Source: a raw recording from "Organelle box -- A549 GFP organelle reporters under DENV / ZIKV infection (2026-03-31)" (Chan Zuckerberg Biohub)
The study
Live A549 human lung adenocarcinoma cells, each well carrying one GFP-tagged organelle marker, were imaged in 3D every 6 h on a spinning-disk confocal. Conditions were two uninfected wells, Dengue virus and Zika virus. The collection allows organelles and cells to be compared with and without infection.

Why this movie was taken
It is one field of uninfected control well B1, one of 18 control fields with this marker (wells A1 and B1); nobody selected it for what it shows, and it may be uneventful. Left: GFP-SEC61B, a marker for endoplasmic reticulum, as a maximum projection that may not span the whole cell depth, reduced in size and shown with gamma 0.7; the brightest parts can saturate. Right: one plane of label-free phase reconstructed from brightfield. Both panels show the same field, at 0.352 µm per pixel. There are only 4 frames, at 0, 6, 12 and 18 h after the first, so cells can move, divide or detach unseen between them. No virus was added to this well. Nuclei and membranes have no channel here. No correction for bleaching, drift or focus was added. Fields of one well may overlap and are not independent replicates.

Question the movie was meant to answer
Without virus, do the number, arrangement and shape of the cells, and the distribution and brightness of the endoplasmic reticulum marker, change over 18 h, and if so how?

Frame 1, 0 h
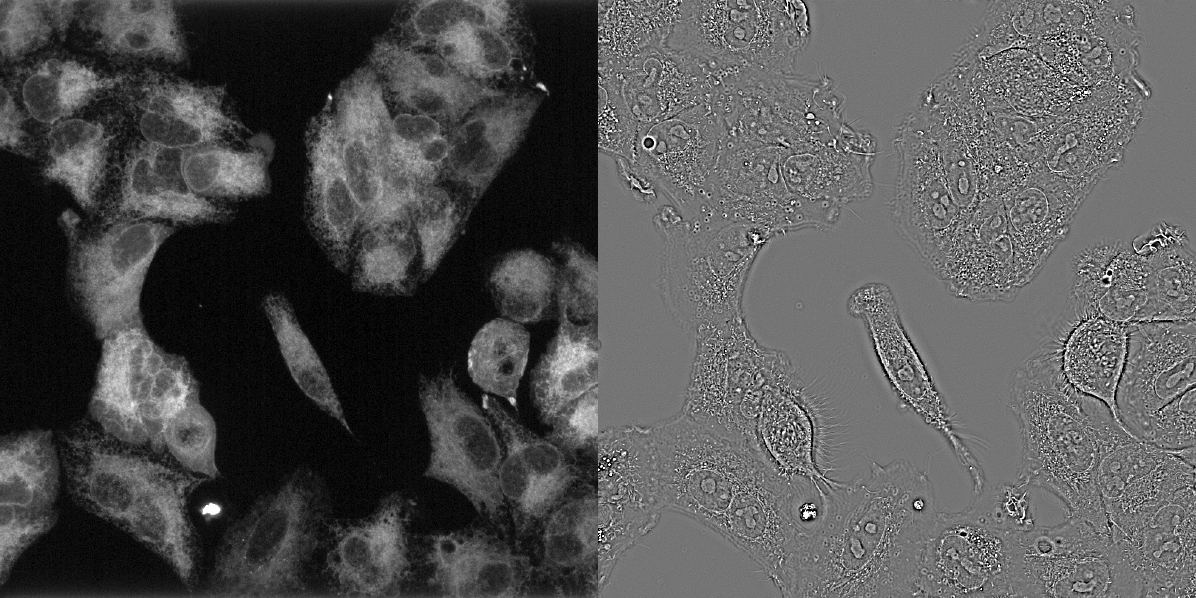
These A549 cells, an epithelial line from a lung adenocarcinoma, are growing as cohesive islands with open substrate between them, so they have room to spread, migrate and divide. SEC61B is a small tail-anchored subunit of the Sec61 translocon, the channel that passes new secretory and membrane proteins into the ER. Its GFP tag therefore maps ER membrane, but does not measure translocation or stress. Dengue and Zika viruses are known to remodel this membrane into replication sites; this uninfected well asks how much the ER and the cells change without them.

The ER looks ordinary in most cells: a continuous nuclear envelope rim, dense membrane beside the nucleus, and a lacy network thinning toward the spread margins. Marker level differs between neighbours, probably through expression and cell thickness. One cell in the left-hand chain holds a cluster of unequal, ER-rimmed nuclear compartments, suggesting a multilobed or micronucleated nucleus, perhaps from an earlier faulty division. A solitary spindle-shaped cell has a broad end and a long thin tail, consistent with migration toward the broad end. Two compact cells remain tethered by retraction fibres; they could be entering or leaving mitosis, or simply detaching, and no chromosome marker decides. A small, intensely bright body is probably a dead-cell remnant.

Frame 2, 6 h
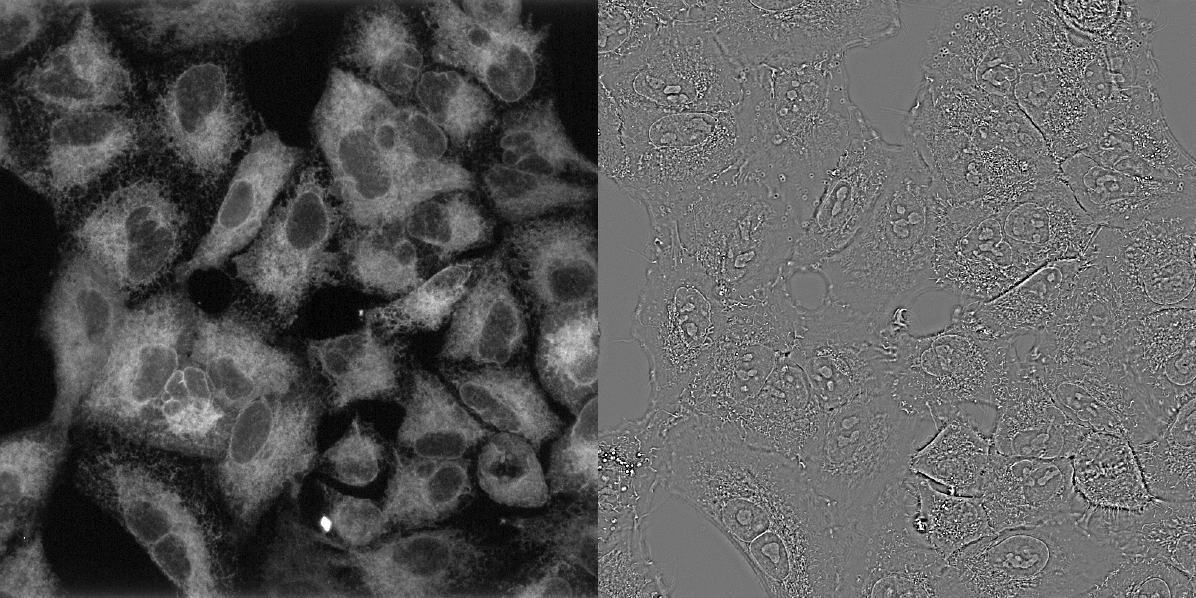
The separate islands have opened out and largely merged into a loose sheet, cutting cell-free substrate from about a quarter of the field to about 7%. Cells must have crawled into the gaps, but net flattening probably contributed little: the covered area grew by about a quarter while nuclei in view rose by roughly a fifth, from about 37 to 44 by eye, so area per nucleus hardly changed. That gain is what a 19 to 27 h doubling time, as reported for A549 (PMC6039982, PMC2657126), would give in 6 h, although arrivals from outside are equally possible. The solitary spindle cell cannot be traced; the elongated cells now in the former gap are candidates.

A rounded, tethered cell at lower right is probably in mitosis. Its SEC61B membrane surrounds a ragged central zone with no nuclear rim, and phase shows a dense bar across that zone, as condensed chromosomes at the spindle equator would. In other human cells the spindle likewise occupies a zone cleared of ER (PMC10336565), but chromosomes are unlabelled here. Two compact neighbours of similar SEC61B level could be recent daughters.

Individual cells that have left the islands show broad oval nuclei and an open peripheral ER lace. The cell with clustered, ER-rimmed nuclear compartments persists, so that abnormality is compatible with at least short-term survival. A flat cell with one oval nucleus occupies the place of its compact neighbour, suggesting re-spreading if it is the same cell. SEC61B shows no obvious gain or loss within the cells.

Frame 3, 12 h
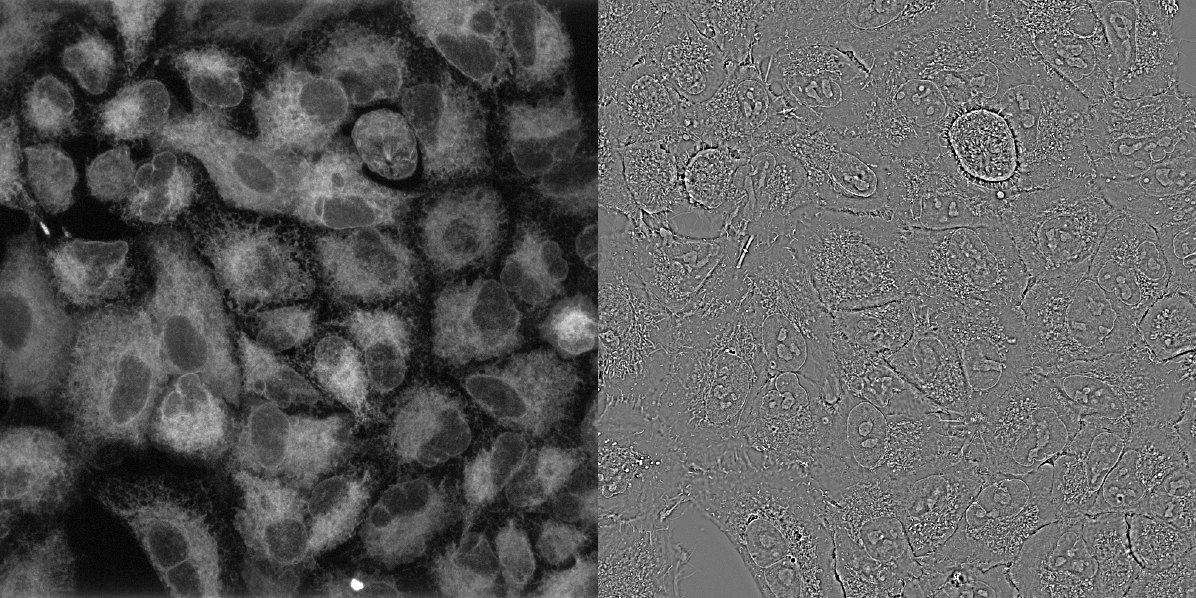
The cells have closed most of the remaining gaps and now form a nearly continuous sheet, with about 1% of the field still bare, mostly an opening at lower left. Nuclei in view have risen to about 51 by eye and area per nucleus has begun to fall, suggesting that division, with possible arrivals from outside, now adds cells faster than the sheet gains ground. Phase shows cell contacts across many ER-poor lanes, so much of that darkness is thin cytoplasm rather than bare substrate.

A rounded cell in the upper middle has a sharp boundary, no clear nuclear rim and ER strands fanning from one bright focus. This fits mitosis, when the nuclear envelope is absorbed into the ER (PMC3501164); the focus could be ER gathered at a spindle pole, but neither chromosomes nor microtubules are labelled. Two similar compact cells at upper left, alike in SEC61B level and lacking clear nuclear rims, could be recent daughters. Where the mitosis-like cell sat at 6 h, two cells now lie with nuclei pressed close to a shared straight border, as daughters that have re-spread would, although the division itself was missed.

The lower-left cell keeps its two closely apposed nuclei. The earlier compartment cluster probably belonged to the small, ER-rich cell with a lobed nucleus now distinct there, not to its larger neighbours. SEC61B otherwise keeps its usual reticular pattern without a clear change in brightness within the cells.

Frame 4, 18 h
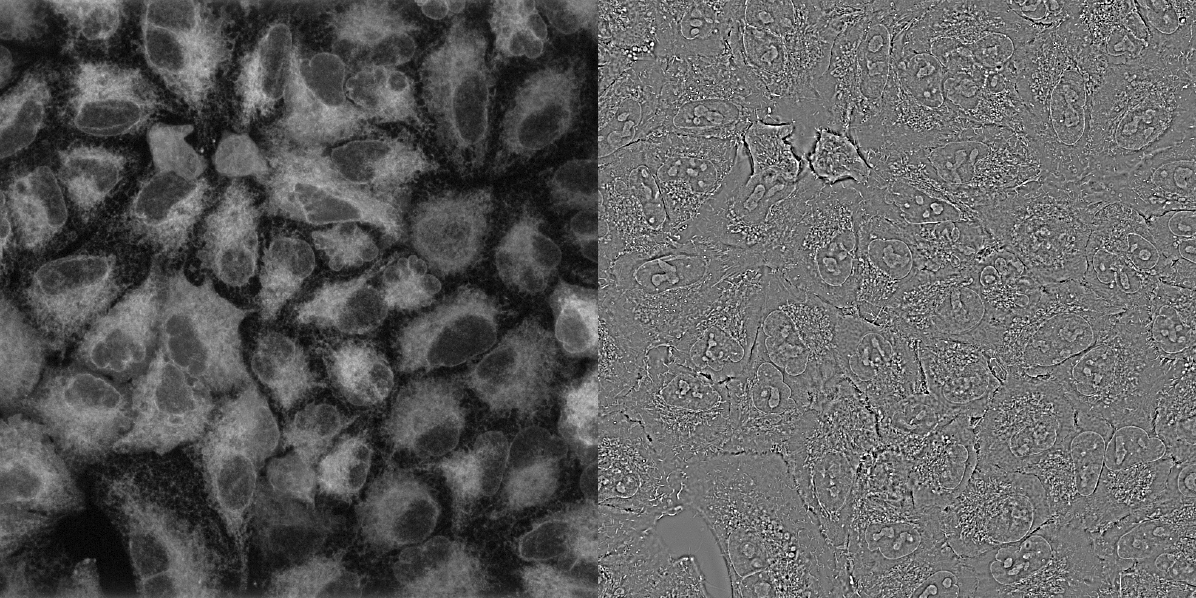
The cells now cover almost the whole field and pack more tightly, probably because division continues with little substrate left to spread into. Nuclei in view have risen to about 60 by eye while the lower-left opening has more than halved, so area per nucleus has fallen by roughly a seventh since 12 h; arrivals from outside could contribute.

The best evidence for division in this interval is a new pair of compact, angular cells at upper left. They lie side by side with similar SEC61B brightness, fine-grained ER, and faint or absent nuclear outlines, while phase shows sharp, tethered borders. They are probably recent daughters re-spreading, although unrelated rounded neighbours are possible. The earlier compact pair at far upper left appears to have flattened into cells with distinct nuclei and lacy ER, which would support the daughter reading if their identities hold. The rounded cell is gone from its former place, but its outcome was missed.

Lobed nuclei occur in several cells, one of them a cluster of small compartments, so nuclear irregularity is part of this uninfected baseline; the original lobed cell can no longer be followed securely. Across 18 h, SEC61B is redistributed mainly with cell spreading and rounding. Signal summed over the field rises as cells fill it, but average brightness within the cell-covered area rises only by about a tenth, which changes in cell thickness or focus could explain.

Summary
Uninfected A549 cells turned separate islands into a nearly continuous epithelial sheet. At 0 h, cohesive islands faced open substrate over about a quarter of the field, crossed by one solitary, apparently migrating cell. By 6 h the islands had opened out and merged, leaving about 7% bare; at 12 h about 1% remained and at 18 h less than 1%, a narrow opening at lower left. Migration must have carried cells into the gaps, but the early closure needed little net flattening: nuclei rose nearly as fast as covered area, so area per nucleus stayed near 900 µm² to 6 h, then fell to about 740 µm² by 18 h. Division probably contributed throughout: mitosis-like rounded cells appear at 6 and 12 h, two closely apposed cells occupy the place of the first at 12 h, and a compact, daughter-like pair appears at 18 h. No division was caught in progress from start to finish.

The ER followed cell shape and probably the cell cycle. SEC61B marked a nuclear envelope rim, dense perinuclear membrane and a thin peripheral lace in spread cells, while compact cells held it in a finer, more even pattern. In the mitosis-like cells the rim was missing, with a cleared central zone at 6 h and strands fanning from a focus at 12 h. This is expected of one continuous membrane network that extends as cytoplasm flattens and is displaced by the spindle.

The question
The movie answers partly. Nuclei in view rise from about 37 to 44, 51 and 60 by eye, give or take a few, a gain of about 60% over 18 h. Reported A549 doubling times of 19 to 27 h (PMC6039982, PMC2657126) would allow division alone to supply this, but arrivals cannot be separated. Arrangement changes most from 0 to 6 h, as islands merge, then more slowly to 18 h, when cells become smaller and more closely packed. ER distribution changes with spreading, rounding and probable mitosis, but keeps its reticular organisation in spread cells. Mean SEC61B signal over the field rises by over 40%, mostly because cells fill it; within the cell-covered area it rises by only about a tenth. Two other control fields changed by about −3% and +9% on the same measure, so no consistent trend is shown, and bleaching and focus are uncorrected. One field of 18 cannot establish the control average.

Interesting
1. An ER-rich cell with clustered nuclear compartments at 0 and 6 h probably remains as the lobed cell at 12 h. A faulty division could have caused this, and the cell may tolerate it. Confidence is moderate for the abnormality, lower for identity. Test with a chromatin label, a lamin marker and frequent imaging.

2. The rounded cell at 6 h has an ER-free central zone crossed by a dense bar in phase, and the one at 12 h has ER strands fanning from a bright focus. Mitotic ER organisation is the likelier reading, with moderate to high confidence at 6 h and moderate at 12 h; for the latter, a cell enclosed by its neighbour is an alternative. Test with chromatin, tubulin and plasma membrane labels, in full 3D at intervals of minutes.

3. The brightest SEC61B cells in view lie at the right edge in all four frames, two of them at 0 and 18 h. If they are one cell or lineage, marker level may be a stable cell property, through expression or ER content, rather than a passing response. Confidence is low, because they are cut by the edge and untracked. Test by tracking lineages and comparing GFP with an independent ER stain, corrected for thickness.

